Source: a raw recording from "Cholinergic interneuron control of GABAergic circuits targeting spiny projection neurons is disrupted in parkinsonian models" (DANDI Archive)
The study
The authors ask how striatal cholinergic interneurons, which release acetylcholine, act on GABAergic interneurons that regulate spiny projection neurons, and compare control mice with Parkinson's disease models.

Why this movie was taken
It is one of many repeated trials, in several fields, slices and mice, collected to measure electrically evoked acetylcholine release; it was not chosen for what it shows. This is a control male C57BL/6 mouse (mouse 3, slice 1, field 2, trial 2), in a live 280 µm sagittal slice; the caption names no drug. Two-photon imaging (920 nm) of GRAB-ACh3.0, a membrane sensor that brightens when it binds extracellular acetylcholine. Left: fluorescence, fixed contrast. Right: dF/F against the 3 s before the pulse, from -20% (black) to +150% (white). The field is a disc 50 µm across; black corners and central dot are unscanned. Clip 0 to 8.477 s, 166 frames, about 0.05 s apart; a single electrical pulse, from a bipolar electrode outside the field, is logged at 4.95 s. Three-frame and spatial smoothing limit fine timing and detail; fine flicker is photon noise. Motion and bleaching are uncorrected. No structures are labelled.

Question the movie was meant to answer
Does the sensor signal in this field change around the pulse, and if so when, where, how much and for how long?

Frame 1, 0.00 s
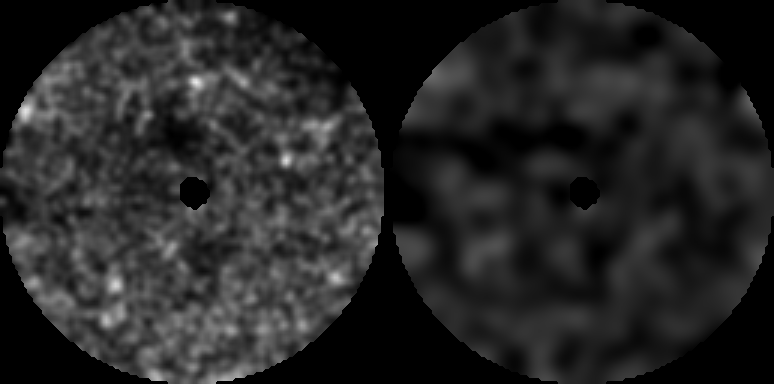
Striatal neuropil is at rest here, about five seconds before the pulse. GRAB-ACh3.0 sits in the membranes of the cells expressing it, giving a fine, dense mesh of fluorescence with scattered brighter spots, as expected from tightly packed thin processes. The few dim patches hold little sensor; they are probably cell bodies or vessels, though nothing is labelled to prove it.

The acetylcholine comes mainly from cholinergic interneurons, only about one percent of striatal cells but with very large axonal arbors [PMC11865219]. In slices they fire on their own at roughly 3-10 Hz, and modelling suggests that transmitter falls quickly near release sites, mainly by diffusion, while the pooled background set by release and acetylcholinesterase takes hundreds of milliseconds to change [PMC8878708]. Acetylcholine acts on muscarinic receptors and on nicotinic receptors, including those on some GABAergic interneurons that control spiny projection neurons.

The pulse should drive axons near the electrode to spike together, testing how much acetylcholine reaches this field and how long the sensor stays occupied.

For now dF/F hovers around zero, with patchy departures both ways. The darkest patches, at the edge and above the centre, partly overlap sensor-poor areas, where photon noise weighs most, so they need not mean less acetylcholine. A steady tonic level would be hidden within the baseline.

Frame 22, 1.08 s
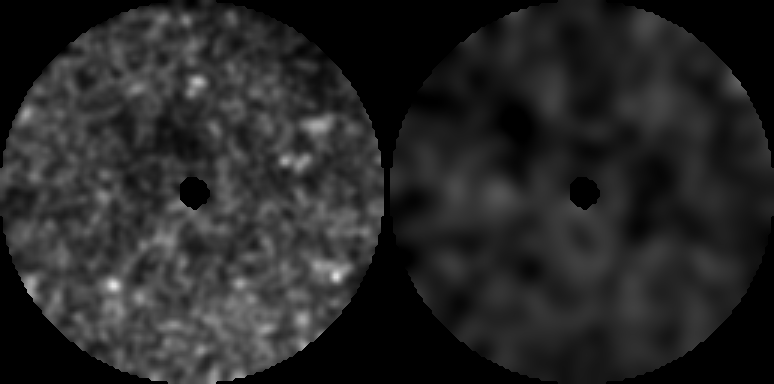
The neuropil stays at rest through this first second, with no discrete acetylcholine transient standing out. Patches of slightly higher or lower dF/F appear in different places from one moment to the next and none spreads, as photon noise would produce. The strong dark patches at 0.00 s had mostly gone by 0.21 s, which supports reading them as noise rather than a local fall in acetylcholine.

The whole field is not perfectly level, however: mean fluorescence sits about 5% above the later baseline from 0.15 to 0.6 s and eases to about 2% by 0.7-1.0 s. Other fields from this study start high and sag in the same way, so bleaching or an early settling of the recording explains it better than a slow fall in acetylcholine tone, though the two can't be separated here. The sensor-rich spots and the sensor-poor patch above the centre keep their places, so the tissue is not sliding sideways.

Cholinergic axons need not be silent. If they fire spontaneously here, as in other slices, small asynchronous releases could stay below detection or merge into a steady tone.

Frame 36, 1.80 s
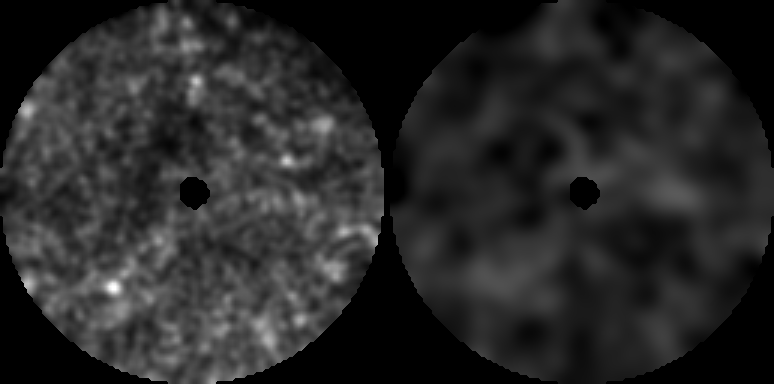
The striatal neuropil is at rest to about 1.70 s, and then GRAB-ACh3.0 begins to brighten locally. From 1.18 to 1.70 s, small departures in dF/F come and go without settling anywhere. At 1.80 s a patch right of the centre, a few micrometres across, jumps to roughly 40% above its baseline, having been near zero at 1.70 s. A weaker patch toward the lower left reaches about 20%, while the left edge dips.

A spontaneous release from tonically firing cholinergic axons is one explanation, because it needs no stimulus and would appear abruptly. Photon noise is the other, and a single sampled moment can't separate them: three-frame smoothing makes even one noisy frame last about 0.15 s. A real release should stay in the same place beyond that and then fade. The sensor-rich spots keep their places, so sideways movement is not the cause, though a slight focus shift could contribute.

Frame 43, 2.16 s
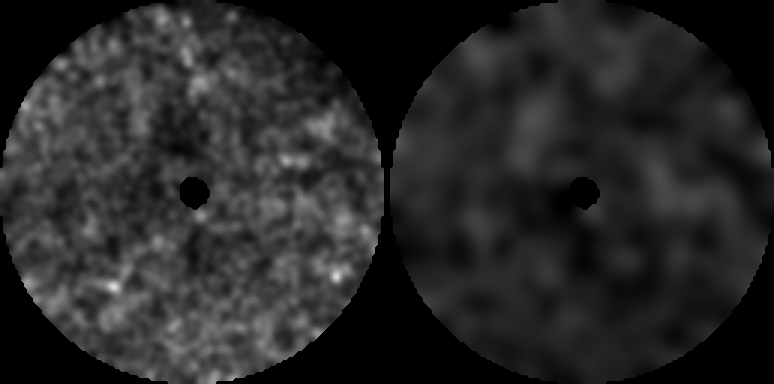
The neuropil may be showing a small spontaneous acetylcholine release. The patch right of the centre, first raised at 1.80 s, reaches about 50% at 1.85 s, stays near 35-40% from 1.95 to 2.11 s and is still about 30% at 2.16 s. It therefore outlasts the three-frame smoothing. At the same time mean fluorescence over the rest of the field climbs from about 3% to 7% at 1.90 s, in every half of the disc, and sinks back to about 3.5% by 2.16 s. Tonically active cholinergic axons could do this if a few release sites fired strongly near that patch and others fired weakly elsewhere.

The case is suggestive, not secure. Chance patches almost this strong relative to local noise turn up in other fields, and a brief change in laser power or focus could lift the whole field. The lower-left patch has blended into the background by about 1.90 s, and a new elongated patch beside the sensor-poor area at 2.11 and 2.16 s is too brief to interpret.

The baseline window opened at 1.95 s, so ongoing tonic acetylcholine, and part of this rise, are now in the reference.

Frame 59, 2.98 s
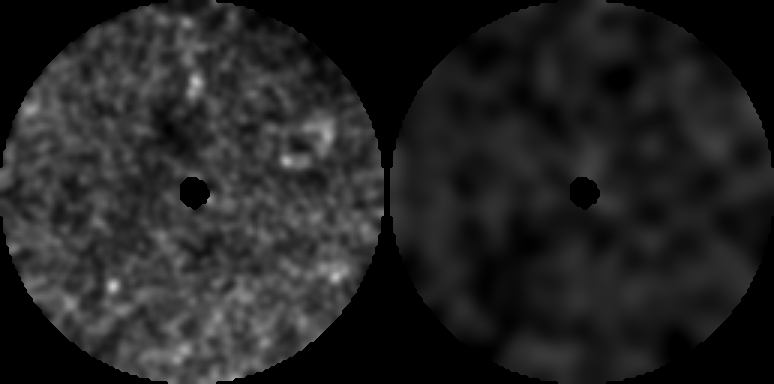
The striatal neuropil settles back to rest. The raised patch right of the centre fades to about 10% by 2.26 s and is gone by 2.41 s, while the whole field falls from about 3-4% to baseline by the same time. That timing fits a small release being cleared and unbound, but also a passing change in laser power or focus, so the possible spontaneous event stays unproven. The elongated patch beside the sensor-poor area has lost its shape by about 2.4 s. A faint patch just above the central dot at 2.83 and 2.98 s is no stronger than fluctuations elsewhere.

A curved, partly ring-shaped structure stands out on the right, about 6-7 µm across, clearest at 2.41 and 2.98 s. Its rim is brighter than the surrounding mesh and its middle darker, so sensor-bearing membrane may be wrapping a small cell profile, a large process or a capillary; nothing labelled decides which. Its rim shows no matching sustained rise in dF/F, so its visibility reflects where fluorescence sits rather than acetylcholine release.

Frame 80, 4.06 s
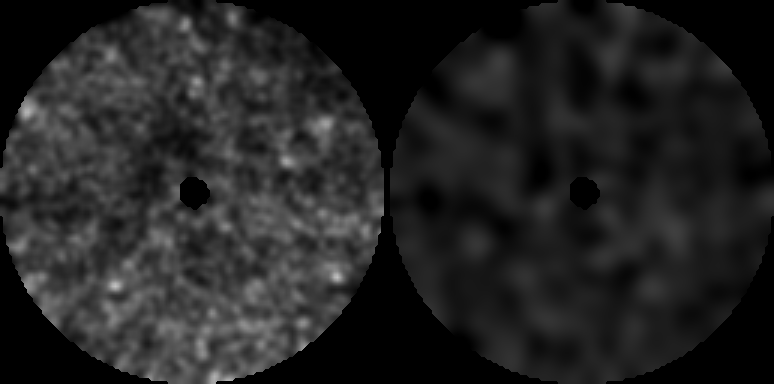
The striatal neuropil remains at rest, about 0.9 s before the pulse, with no acetylcholine release above the noise. The brightest dF/F patches, just above and right of the centre at 3.19 s and near the upper right edge at 3.34 s, are each gone by the next sampled moment, about 0.15 s later. That is no longer than three-frame smoothing would stretch a noisy frame, so noise is the likelier cause, though a very small, brief release can't be excluded. A dip at the upper left edge at 3.90 s has largely recovered by 4.06 s, so it is no evidence of falling tone.

These moments belong to the baseline window, so dF/F averages near zero by construction. Within it, mean fluorescence still sinks slowly, from about 1% above to 2% below the reference; bleaching is the simplest cause, and a slow loss of tonic acetylcholine can't be told apart from it. The partly ring-shaped structure recurs in the same place, clearest at 3.90 s, supporting a real profile. A short row of bright spots above the sensor-poor area also persists, possibly membrane along one process, though nothing labelled identifies it.

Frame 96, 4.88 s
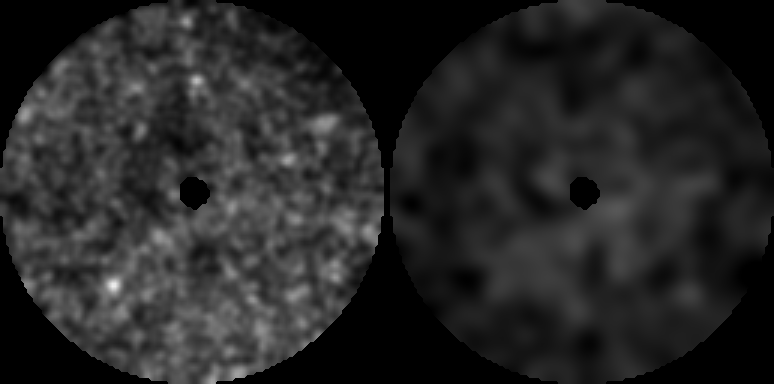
The striatal neuropil stays at rest until about 4.83 s, with weak dF/F patches that keep changing place and no sustained acetylcholine release; the field mean holds steady at about 2% below the reference. At 4.88 s a faint, broader rise appears around the centre, strongest below and to its right. It averages about 13% near the central dot, fades outward and is absent at the rim, so the field mean climbs by only about 5 points.

This frame is labelled just before the pulse logged at 4.95 s. Three-frame smoothing mixes in a quarter of the next scan, so if that scan includes the pulse, the first evoked acetylcholine would leak backward in time. The concentric pattern suggests that the scan reaches the centre late, so that only the inner part was imaged after the pulse. Noise or a spontaneous release would have no reason to be arranged this way. If this is the evoked response, the rise should strengthen and spread over the next frames.

The ring-shaped profile is clearest at 4.32 and 4.47 s, then only in fragments by 4.88 s, while the lower-left spot fades around 4.47 to 4.73 s and returns. Without matching dF/F changes, these probably reflect noise or slight focus shifts.

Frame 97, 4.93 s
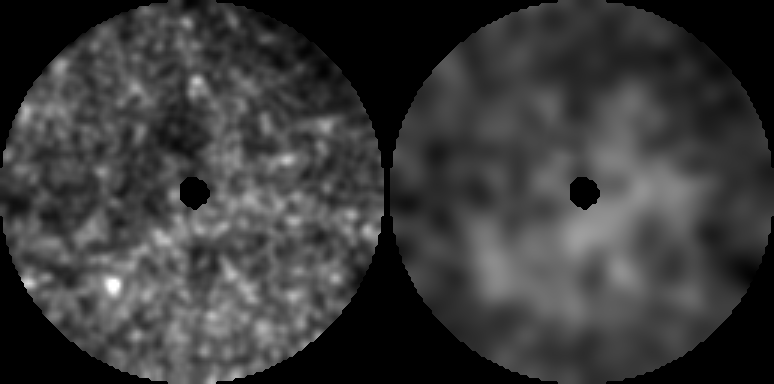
Cholinergic axons have very probably begun releasing acetylcholine in response to the pulse. GRAB-ACh3.0 brightens across the neuropil within one frame, to about 28% dF/F on average and 65-80% in the strongest patches, far above earlier flicker. This strengthens the faint rise at 4.88 s and favours backward leakage from three-frame smoothing. That smoothing could also explain a response labelled just before the logged 4.95 s, so exact onset and latency can't be read here.

The pulse probably makes many axons spike nearly together, opening calcium channels and fusing vesicles at scattered release sites faster than acetylcholine can be cleared. The signal falls off concentrically, from about 52% near the centre to 15% at the rim. The same pattern at the same moment appears in a field from another slice of this mouse, so it most likely reflects the order in which the disc is scanned, with the centre sampled last, rather than release starting in the middle. The lower half also leads the upper half. Raw fluorescence rises too, while bright spots keep their places, arguing against movement as the main cause.

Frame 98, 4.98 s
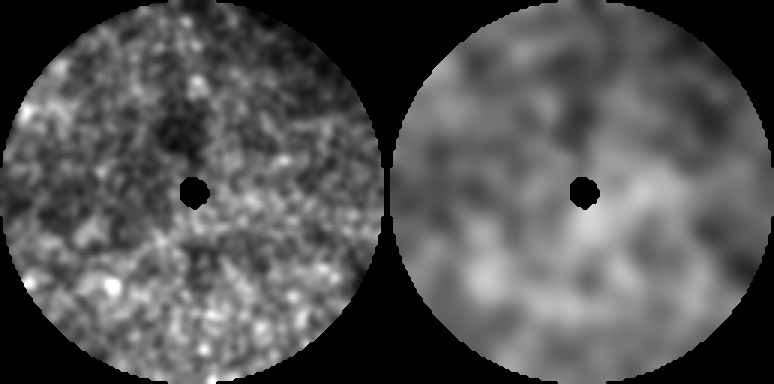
Evoked acetylcholine is still building up, with sensor occupancy rising across nearly the whole neuropil. GRAB-ACh3.0 doubles to about 58% dF/F on average, with half the field between 40 and 70% and the strongest patches at about 110-120%. The rim is catching up with the centre, as expected if the scan simply samples the edge earlier in each frame. Beyond that scan pattern no front crosses the field, so many release sites scattered through the neuropil probably fired almost together, with diffusion filling in the gaps; a front crossing 50 µm within one frame would be missed.

The stepwise climb doesn't prove that release itself is continuing: three-frame smoothing would turn an abrupt rise into a ramp, and sensor activation adds its own delay. The lower half responds more than the upper half, and the sensor-poor area above the centre responds less. The bright ring-shaped profile on the right hardly brightens, by only about a quarter, so its fluorescence may come from sensor that acetylcholine cannot reach, or from something other than sensor. Landmarks stay in place, so movement remains an unlikely cause.

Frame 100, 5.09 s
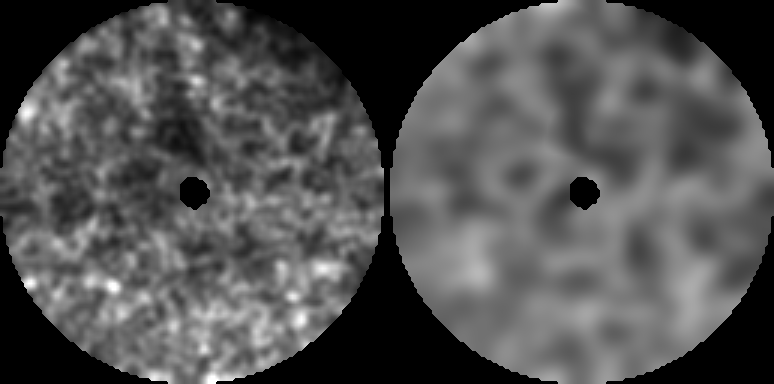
Evoked acetylcholine reaches its peak and turns over. GRAB-ACh3.0 tops out at about 64% dF/F on average at 5.03 s, roughly 0.1 s after the logged pulse, with the rim now level with the middle of the field. By 5.09 s occupancy is already falling, to about 54%. The hot spot just below the centre drops fastest, from about 110% at 4.98 s to 60%, partly because the centre is sampled later in each scan and so is always slightly ahead; the lower-left patch peaks near 120% and is still close to 100%.

This fits a brief, synchronous burst of release, after which diffusion and acetylcholinesterase remove free transmitter while the sensor unbinds more slowly. Scan order can't explain why, at the peak, the lower half reaches about 77% and the upper half about 58%. Release site density, recruitment by the electrode or the share of fluorescence coming from responsive sensor could differ between them.

The ring-shaped profile stays barely responsive, at about 25% or less against 55-65% for the field, although it is brighter than its surroundings at rest. The field-wide turn comes without any sideways shift of landmarks, so it reflects sensor occupancy rather than movement.

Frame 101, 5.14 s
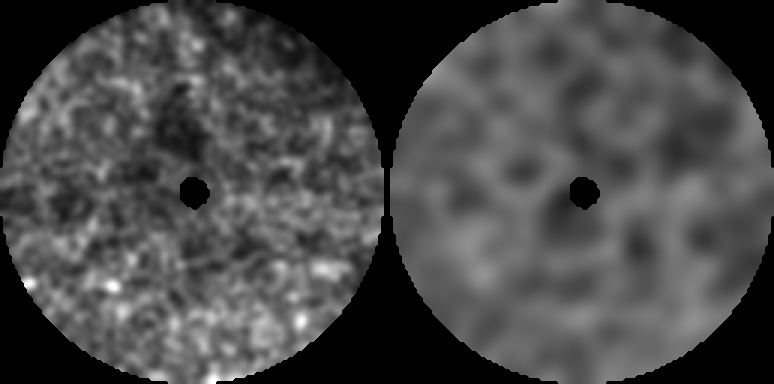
Acetylcholine occupancy of the sensor keeps falling across the neuropil, about 0.2 s after the logged pulse, in the second step down since the peak. GRAB-ACh3.0 drops from about 54% to 43% dF/F on average, which is two thirds of its peak height, and the lower-left patch fades in place from about 100% to 70-75%. The decline is broad, with no retreating edge, as expected if release has largely ended and diffusion and acetylcholinesterase are removing transmitter throughout the tissue. Sensor unbinding probably limits the visible decay, so free acetylcholine may already be much lower.

A patch just below and left of the centre is lower, at about 20%. The centre is sampled slightly later in each scan and therefore looks further along its decay, but this patch falls more than that; noise is likelier than unusually fast local clearance. A small low-response spot left of the centre stays in place, perhaps a profile with little responsive membrane, but overlapping three-frame averages could also preserve it.

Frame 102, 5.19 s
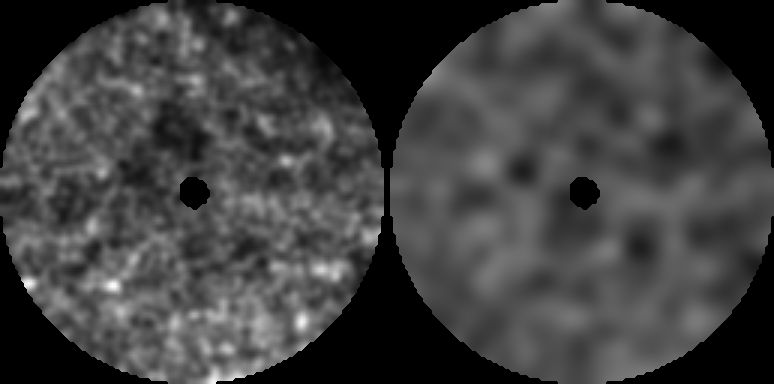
Acetylcholine is still coming off the sensor throughout the neuropil, making this a third consecutive step down. GRAB-ACh3.0 falls to about 33% dF/F on average, roughly half its peak height only 0.15 s after the peak, and the lower-left patch drops to about 50%, so the early hot spot stands out much less. Such a broad decline fits removal all through the tissue, with little or no new release, rather than transmitter draining toward one side. Most of the field is still above baseline about 0.25 s after the logged pulse, probably because sensor unbinding outlasts free acetylcholine.

The patch below and left of the centre hardly falls further while its surroundings approach it, which weakens any case for unusually fast clearance there. Small spots left of the centre, and below and right of it, are already near baseline, and a low region at the upper right borders the weakly responding ring-shaped profile. Some of these could be profiles with little responsive membrane, but consecutive smoothed frames share data, so their persistence isn't independent evidence.

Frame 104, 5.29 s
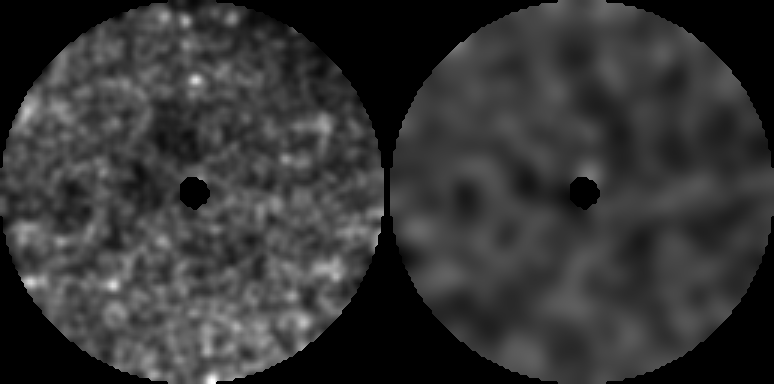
Acetylcholine keeps coming off the sensor across the whole neuropil, and most of the evoked signal is now gone about 0.35 s after the logged pulse. GRAB-ACh3.0 steps down to about 24% and then 19% dF/F on average, less than a third of its peak height. Raw fluorescence dims with it while landmarks stay put, so occupancy is falling rather than the tissue moving. The steps shrink as less signal remains, halving roughly every 0.15 s, as expected if little new release opposes removal of transmitter and unbinding.

The low spot toward the upper right has lost its shape, while the one left of the centre softens and begins to shift, and another emerges farther left. Such shifting favours noise over fixed unresponsive profiles for at least some of them. The small brighter patch beside the unscanned centre is also unconvincing as release.

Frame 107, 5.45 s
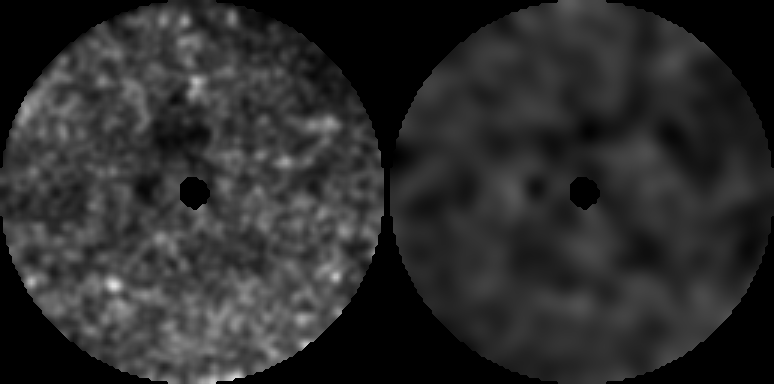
Acetylcholine occupancy of the sensor is now approaching its pre-pulse level across the whole neuropil, about 0.5 s after the logged pulse. GRAB-ACh3.0 slides from about 16% to 9% dF/F on average, while the brighter raw landmarks keep their places. The field sat about 2% below the reference just before the pulse, so roughly a sixth of the peak height remains. The descent is field-wide and has no second rise, so one brief release is being cleared and unbound, with no sign of a prolonged or rebound release.

The bright patch beside the unscanned centre is gone by 5.34 s, so nothing supports a release event there. The low spot left of the centre has moved: the place that was low up to 5.24 s recovers to above the field mean by 5.39 s, and a new dip lies about 2.5 µm closer to the centre, over a dim raw patch. It is therefore not one fixed unresponsive profile, and noise over sensor-poor tissue probably explains it. Dips above the centre overlap the sensor-poor area too, so they don't show acetylcholine falling below tone.

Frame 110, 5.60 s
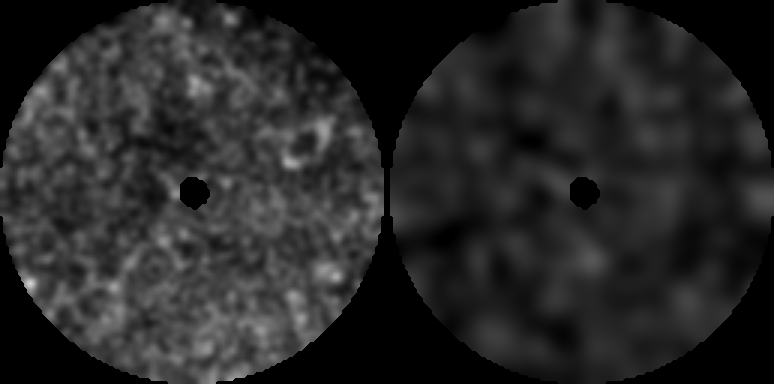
Acetylcholine occupancy of the sensor is close to its pre-pulse level, but not quite there, about 0.65 s after the logged pulse. GRAB-ACh3.0 eases from about 7% to 3% dF/F on average, with much smaller steps than before. Because the field had sunk to about 2% below the reference by the time of the pulse, some 5 points of the response still remain: the slow tail of clearance and unbinding.

A patch below the centre, near an early hot spot, stays raised and reaches about 25-35% at 5.60 s. Lingering occupancy or a small local release is possible, but other patches come and go similarly, including one at the right edge, so neither is secure.

The ring-shaped profile closes again on the right and a fainter arc appears at lower left, while the lower-left bright spot fades. The ring is easier to see partly because the surrounding neuropil, which had brightened far more than its rim, has now dimmed again; a slight focus shift may also contribute.

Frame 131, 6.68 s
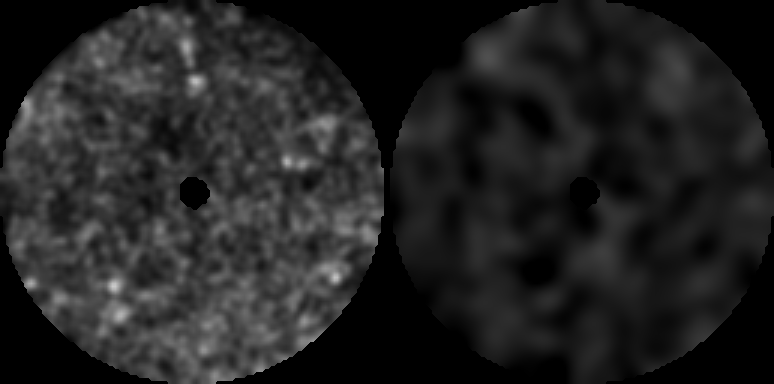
Acetylcholine occupancy of the sensor completes its return: GRAB-ACh3.0 reaches its level from just before the pulse by about 5.9 s, nearly 1 s after the pulse, and stays there to 6.68 s. That level is about 2% below the reference because the baseline itself had been drifting down. Isolated patches up to about 25-30% change place from one sampled moment to the next, much like the flicker before the pulse. The raised patch below the centre at 5.60 s is gone by 5.75 s; fainter patches near there at 5.96 and 6.68 s are not continuous, so lingering occupancy or local release is unlikely.

No second field-wide rise appears, so a single pulse left no detectable delayed release. In other work, cholinergic interneurons can pause after synchronous activation, but no sustained field-wide undershoot below the immediate pre-pulse level is evident here. A shallow loss of tone could hide in noise or bleaching.

Dips left of and around the centre keep shifting, which fits noise rather than one fixed unresponsive profile. The row of spots above the sensor-poor area reappears as a short line by 6.47 s, supporting membrane along one process.

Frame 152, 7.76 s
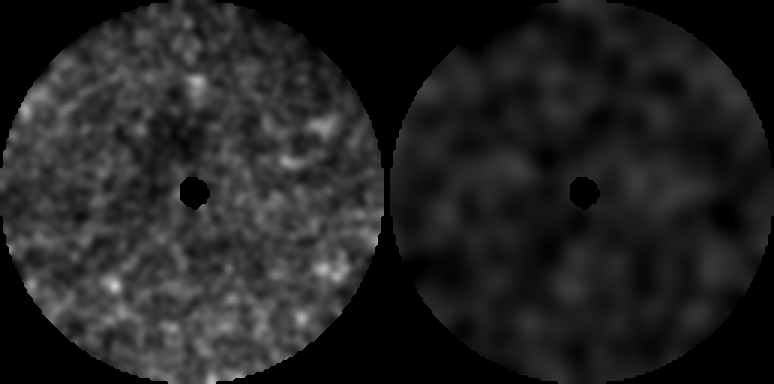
The neuropil stays at rest out to about 2.8 s after the logged pulse, with acetylcholine occupancy of the sensor indistinguishable from its pre-pulse level. GRAB-ACh3.0 stays near 0% dF/F with shifting flicker, and raw fluorescence shows no obvious drift. The evoked release therefore left no detectable lasting change in tone, although a small one could be offset by bleaching or hidden in noise. Whether the axons have regained their full capacity to release can't be judged without a second pulse.

Two patches stand out briefly: one left of the centre at 7.40 s, gone by 7.60 s, and one at the lower left at 7.60 s, gone by 7.76 s. The second coincides with brightening of the lower-left raw spot, so noise or a slight focus shift probably explains it better than local release, which isn't strictly excluded. The ring-shaped membrane profile looks nearly closed at 7.04 s and fragmentary at 7.19 s without a matching dF/F rise, again pointing to noise or focus.

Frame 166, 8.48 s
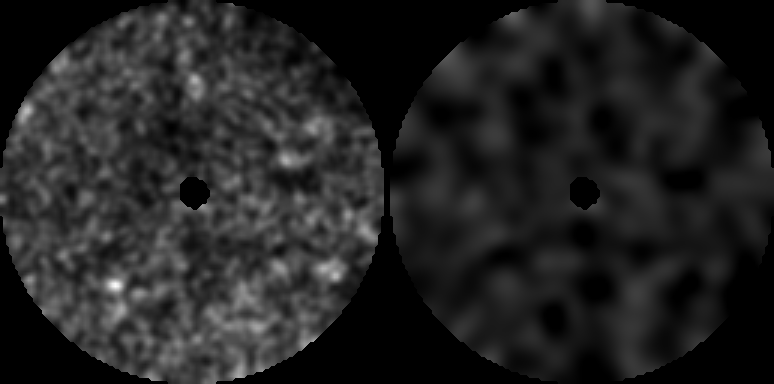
The neuropil ends the recording at rest, about 3.5 s after the logged pulse, with acetylcholine occupancy of GRAB-ACh3.0 still indistinguishable from its level just before the pulse. A patch just above the centre at 8.01 s and one below it at 8.37 s each fade within a few frames. A dip beside the ring-shaped profile at 8.01 and 8.12 s is gone by 8.22 s, so none is a secure local change. The grainier final frame probably has fewer neighbours to average, which may also explain the strong dark patches at 0.00 s.

Overall, this field gave one large, field-wide acetylcholine transient: it peaked about 0.1 s after the logged pulse at 64% dF/F on average, halved roughly every 0.15 s, had lost two thirds of its height by 0.35 s and was back at its pre-pulse level within about 1 s. That fits synchronous release followed by rapid clearance and sensor unbinding. A much smaller rise near 1.8-2.2 s may have been spontaneous release, but is unproven. Neither acetylcholinesterase's role nor the effect on GABAergic interneurons was tested here.

